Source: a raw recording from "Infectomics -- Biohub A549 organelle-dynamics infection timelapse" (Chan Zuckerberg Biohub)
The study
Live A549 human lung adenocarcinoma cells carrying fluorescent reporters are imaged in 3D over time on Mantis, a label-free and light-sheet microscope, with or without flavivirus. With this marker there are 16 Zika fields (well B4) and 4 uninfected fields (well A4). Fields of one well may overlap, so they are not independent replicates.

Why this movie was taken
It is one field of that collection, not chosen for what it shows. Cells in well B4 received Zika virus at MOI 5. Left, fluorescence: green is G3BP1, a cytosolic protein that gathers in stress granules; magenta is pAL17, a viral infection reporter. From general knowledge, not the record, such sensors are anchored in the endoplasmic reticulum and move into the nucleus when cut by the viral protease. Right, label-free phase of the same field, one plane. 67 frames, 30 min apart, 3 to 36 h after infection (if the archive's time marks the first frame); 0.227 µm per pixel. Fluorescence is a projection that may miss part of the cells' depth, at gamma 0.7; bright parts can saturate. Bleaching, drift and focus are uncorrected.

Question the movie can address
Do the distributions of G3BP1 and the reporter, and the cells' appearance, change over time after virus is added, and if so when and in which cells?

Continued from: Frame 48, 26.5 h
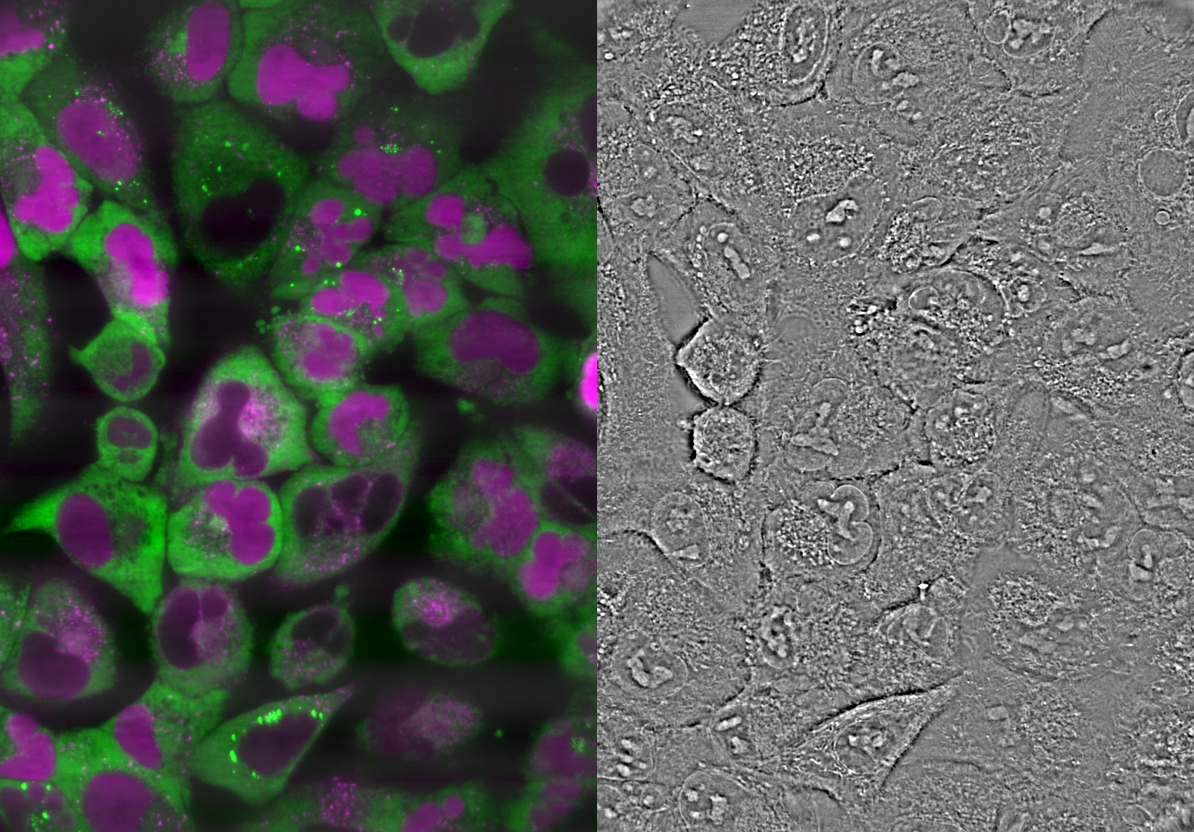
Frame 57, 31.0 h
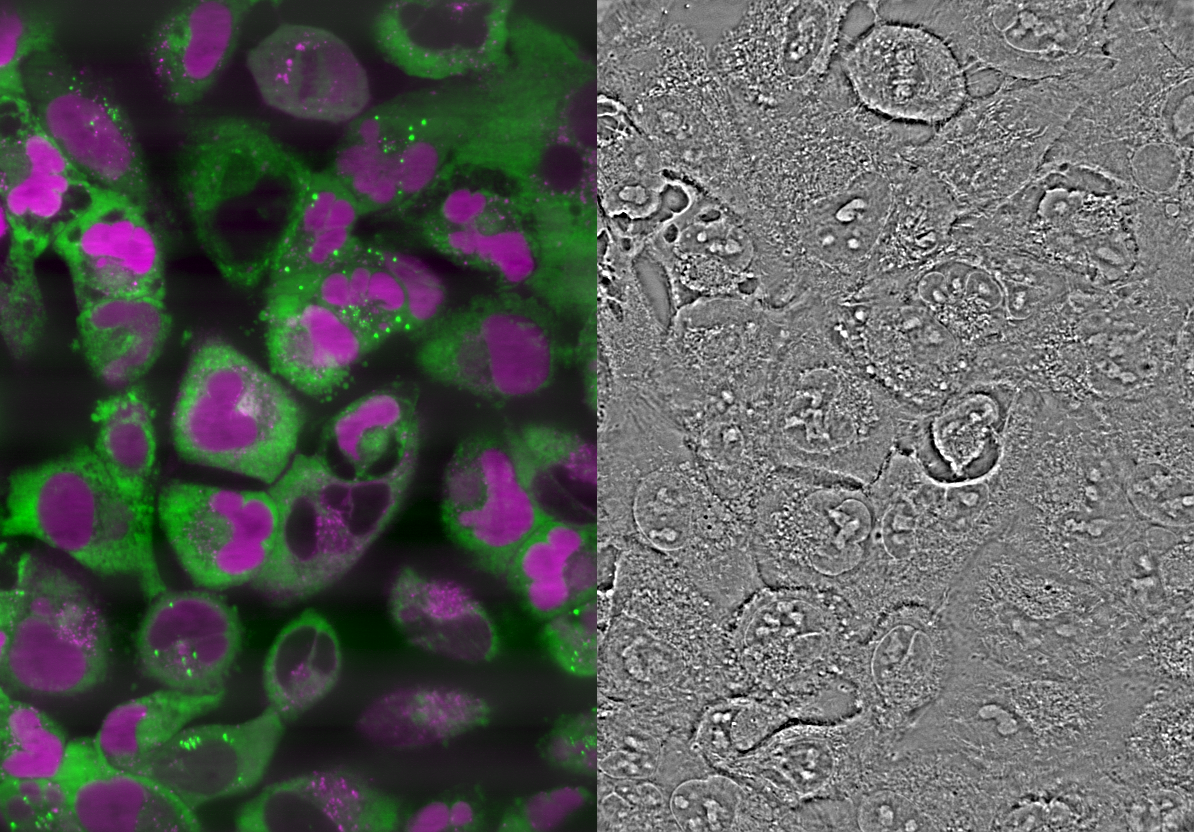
The upper lobed central cell repeats the pAL17 relocation of its lower neighbour. At 26.5 h its reporter sits beside a dim nucleus; the nucleus matches the nearby cytoplasm by about 28 h and is about twice as bright by 31 h, without division. Gradual import of a protease-cut fragment fits this best and supports delayed, patchy infection, though no cleavage-dead control is shown. The neighbouring multinucleate cell stays dim.

Injury-like changes now appear in reporter-positive cells. At the left edge, small G3BP1-free spaces resembling vacuoles are present by 27.5 h, then enlarge and spread to the next cell by 31 h; Zika can swell the ER this way in other work [PMC6971992]. One of the small central pair contracts from about 28 h, and a crescent-shaped space surrounds much of it by 31 h: a vacuole, retraction, or engulfment by its neighbour. Its sister stays spread but keeps blebbing.

Even so, the upper cell with nuclear pAL17 releases its reporter by 30 h and has a metaphase plate by 30.5 h. The upper-central cell finally clears its granules, while reporter-positive neighbours develop larger ones. The old lower-left blebber alternates between smooth and blebbed with its nucleus intact, and carries G3BP1 granules from about 30 h.

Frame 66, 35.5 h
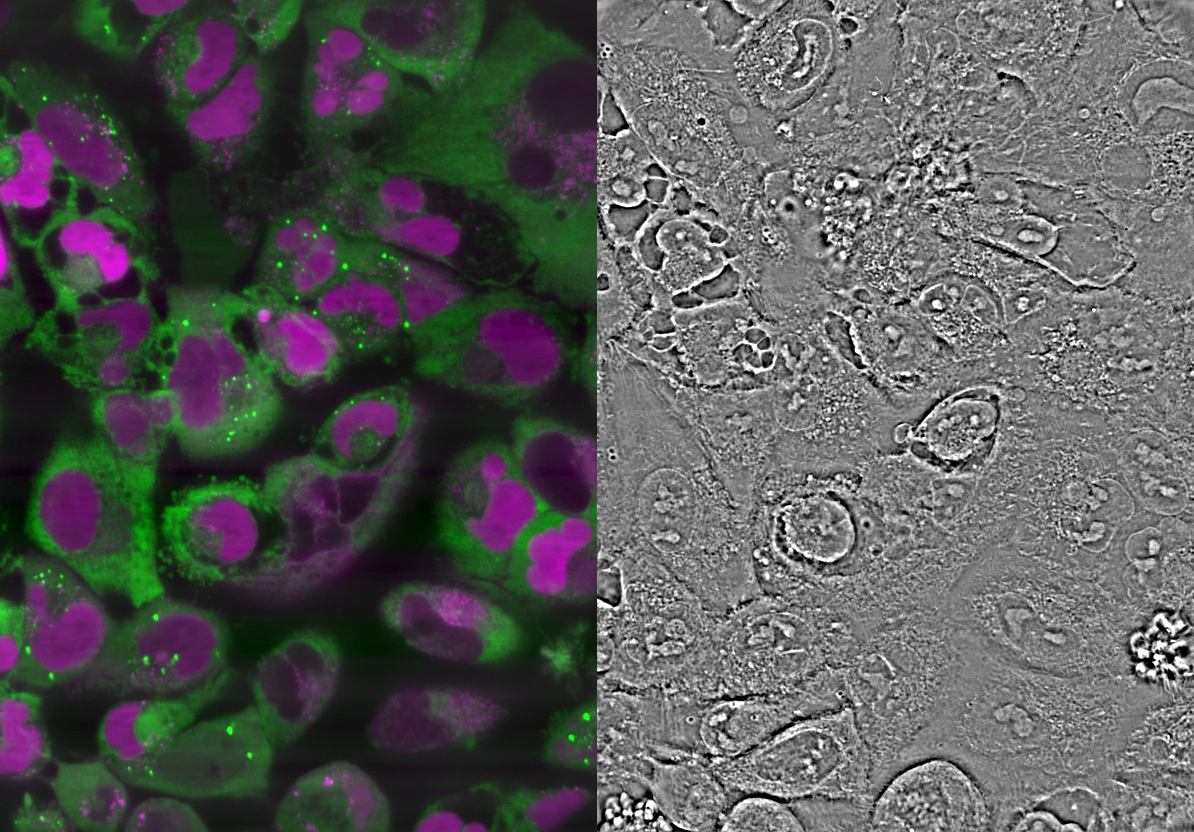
Cell death now becomes the main change. The large upper-central cell is still spread at 31.5 h, but by 32 h it has broken into a cluster of G3BP1-filled bodies. Its reporter-positive neighbour follows by 32.5 h. This rapid fragmentation resembles apoptosis, though no caspase marker shows it. By 35 h a smooth, faint G3BP1 compartment replaces the first cluster, perhaps secondary swelling. Two more cells are blebbed clusters, one first in view at the field edge by 32 h and one at the opposite edge by 35 h. The first victim never showed nuclear pAL17, but its reporter was so dim that cleavage could have been missed, so this death neither requires nor excludes infection. Its granule clearance at 31 h preceded death rather than recovery.

The left-hand reporter-positive cells become more vacuolated, consistent with ER swelling, although some spaces may lie between retracting cells. The lobed central cell gains G3BP1 granules from 33 h. The contracted cell's crescent closes, then reopens, so reversible retraction now seems likelier than engulfment. Another reporter-positive cell, the lower lobed one beside the multinucleate cell, rounds up with a G3BP1-rich margin, and a gap opens beside its nucleus from about 34 h.

The metaphase cell has divided by 31.5 h, with pAL17 back in both daughter nuclei by 32 h.

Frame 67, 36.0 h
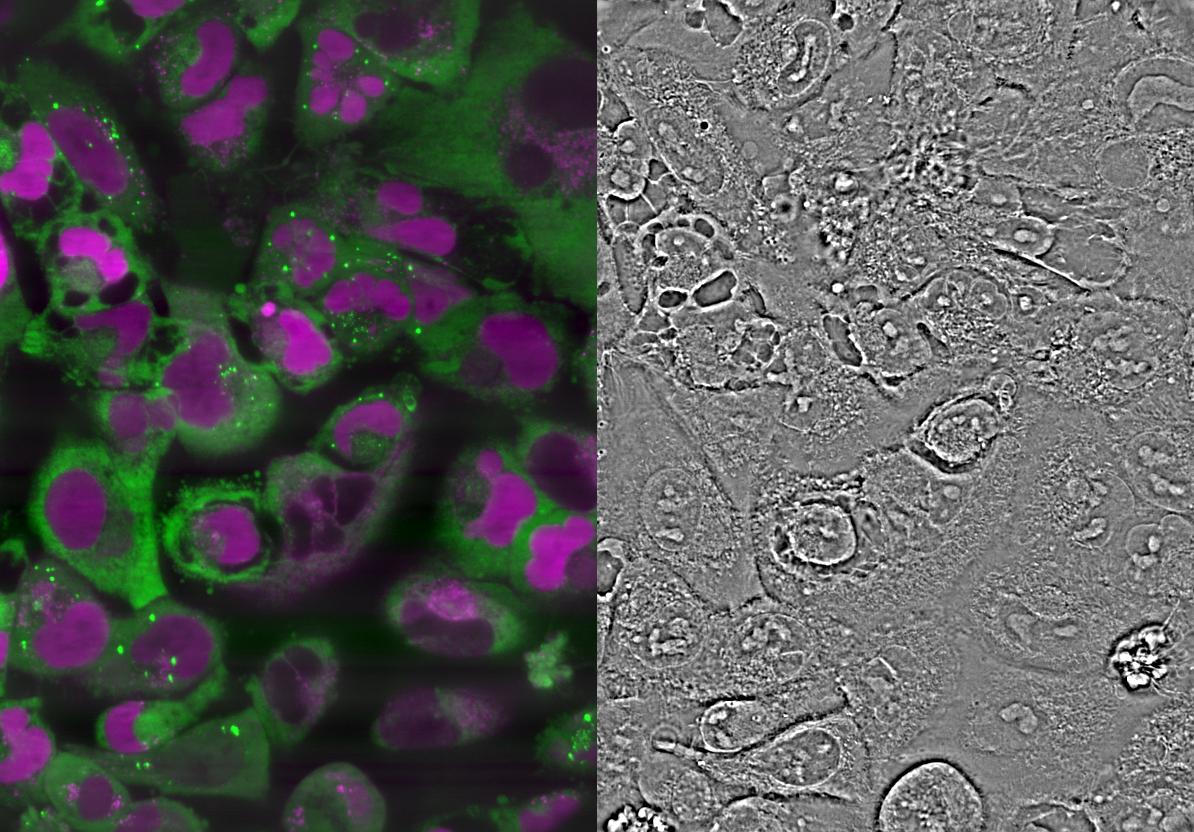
Injury deepens in one reporter-positive cell, the rounded one with a G3BP1-rich margin beside the multinucleate cell. At 35.5 h a G3BP1-poor crescent lies on one side of its nucleus; by 36 h the gap runs most of the way around, with bright G3BP1 outside it. Simple retraction from a neighbour explains an enclosed gap poorly. A perinuclear vacuole, perhaps swollen ER, or one cell inside another fits better, though the projection cannot separate these. The contracted cell nearby pushes out G3BP1-lined blebs at its outer end, its nucleus intact. The left-hand vacuolated cells reshape their spaces, and the fragmented cells stay fragmented.

The movie ends with pAL17 nuclear in many cells but dim in the multinucleate one, and with G3BP1 granules in only some cells. In three uninfected fields of the same experiment nuclei remain dimmer than their surroundings for pAL17 to 36 h, and no comparable granule-filled cell appears; late vacuolation is also absent from the two inspected by eye. Late, patchy infection is therefore well supported, but granules, reporter and death coincide only partly, so the cause of death in any one cell remains open.

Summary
In these A549 cells, G3BP1 reports stress-granule assembly, and pAL17 probably reports viral protease by moving from cytoplasm to nucleus. At 3 h G3BP1 is diffuse and pAL17 mostly cytoplasmic. One field-edge cell assembles granules at 5.5 and 8.5 h, clearing them fully and then mostly, with a weak flare near 11 h, suggesting that translation there repeatedly stalls and restarts. Early nuclear-reporter candidates are bright by 15 h. More nuclei fill by 17 h, and many exceed their cytoplasm by 22 h, which fits import of a cut fragment, though not every nucleus gains it. Cytoplasmic puncta also fade, but they do so in uninfected cells too. From 16 h granules form in reporter-positive cells, and from 20 h in a reporter-dark one. Division continues to about 32 h, including in reporter-positive cells, with one three-way division at 23.5 h. Left-hand reporter-positive cells vacuolate from about 27.5 h, and several cells fragment from 32 h, probably by apoptosis. Surface blebbing and lobed nuclei also occur in uninfected cells, and blebbing alone was often reversible.

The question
The movie answers largely. All three readouts change. Relative to its surroundings, reporter in nuclear areas rises from about 0.7 at 3 h to 1.0 at 17 h and 1.4 at 36 h. A second field of the same infected well, which may overlap this one, follows the same course, while three uninfected fields stay between about 0.7 and 0.9. The two lobed central cells relocate pAL17 late without dividing, at about 23 h and 28 h; some nuclei stay dim at 36 h. G3BP1 condenses only in some cells: the field-edge cell early (5.5 h), a reporter-positive upper-central cell (16 and 19 h), then the reporter-dark upper-central cell (20 h) and many others later. Appearance changes most after 27 h, with vacuoles and fragmentation evident at 36 h. The uninfected fields show no comparable granule-filled cell, and the two inspected by eye show no late vacuolation. Nuclear reporter is therefore well tied to infection of the well, and late granules and vacuoles probably are. With one well per condition and no independent viral marker, infection cannot be assigned cell by cell, and granules, reporter and death do not line up cell by cell.

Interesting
First, G3BP1 granules recur about every 3 h: at 5.5 and 8.5 h in the field-edge cell, whose nuclei stay reporter-poor, and at 16 and 19 h in a reporter-positive cell. Feedback between PKR and GADD34 could drive this; GADD34 dissolves granules by restoring translation [PMC6971992]. I am confident of these two pairs of bursts, less of the field-edge cell's weaker third, and unsure of the cause. Tests: count cycles in infected and uninfected cells, add a translation reporter, and remove PKR or GADD34.

Second, a cell with nuclear pAL17 releases it at mitosis (18.5 h), and both daughters regain it by 19.5 h; another repeats this by 32 h. Cells with active protease may still divide. In a dengue sensor of this design, nuclear entry needs an active viral protease [PMC12336820]. The redistribution is clear, infection of these two cells less so. Test: a cleavage-dead reporter, with viral RNA or NS3 staining in tracked lineages.

Third, reporter-positive cells on the left develop large G3BP1-free spaces, while the granule-bearing, reporter-dark upper-central cell fragments within 30 min, by 32 h. Zika can kill both through ER-derived vacuoles and through apoptosis [PMC6971992]. Virus may injure cells here by more than one route, or the dark cell, whose reporter is too dim to judge, may die from bystander stress. Confidence is low to moderate. Test: an ER-membrane marker, a caspase sensor and viral staining.

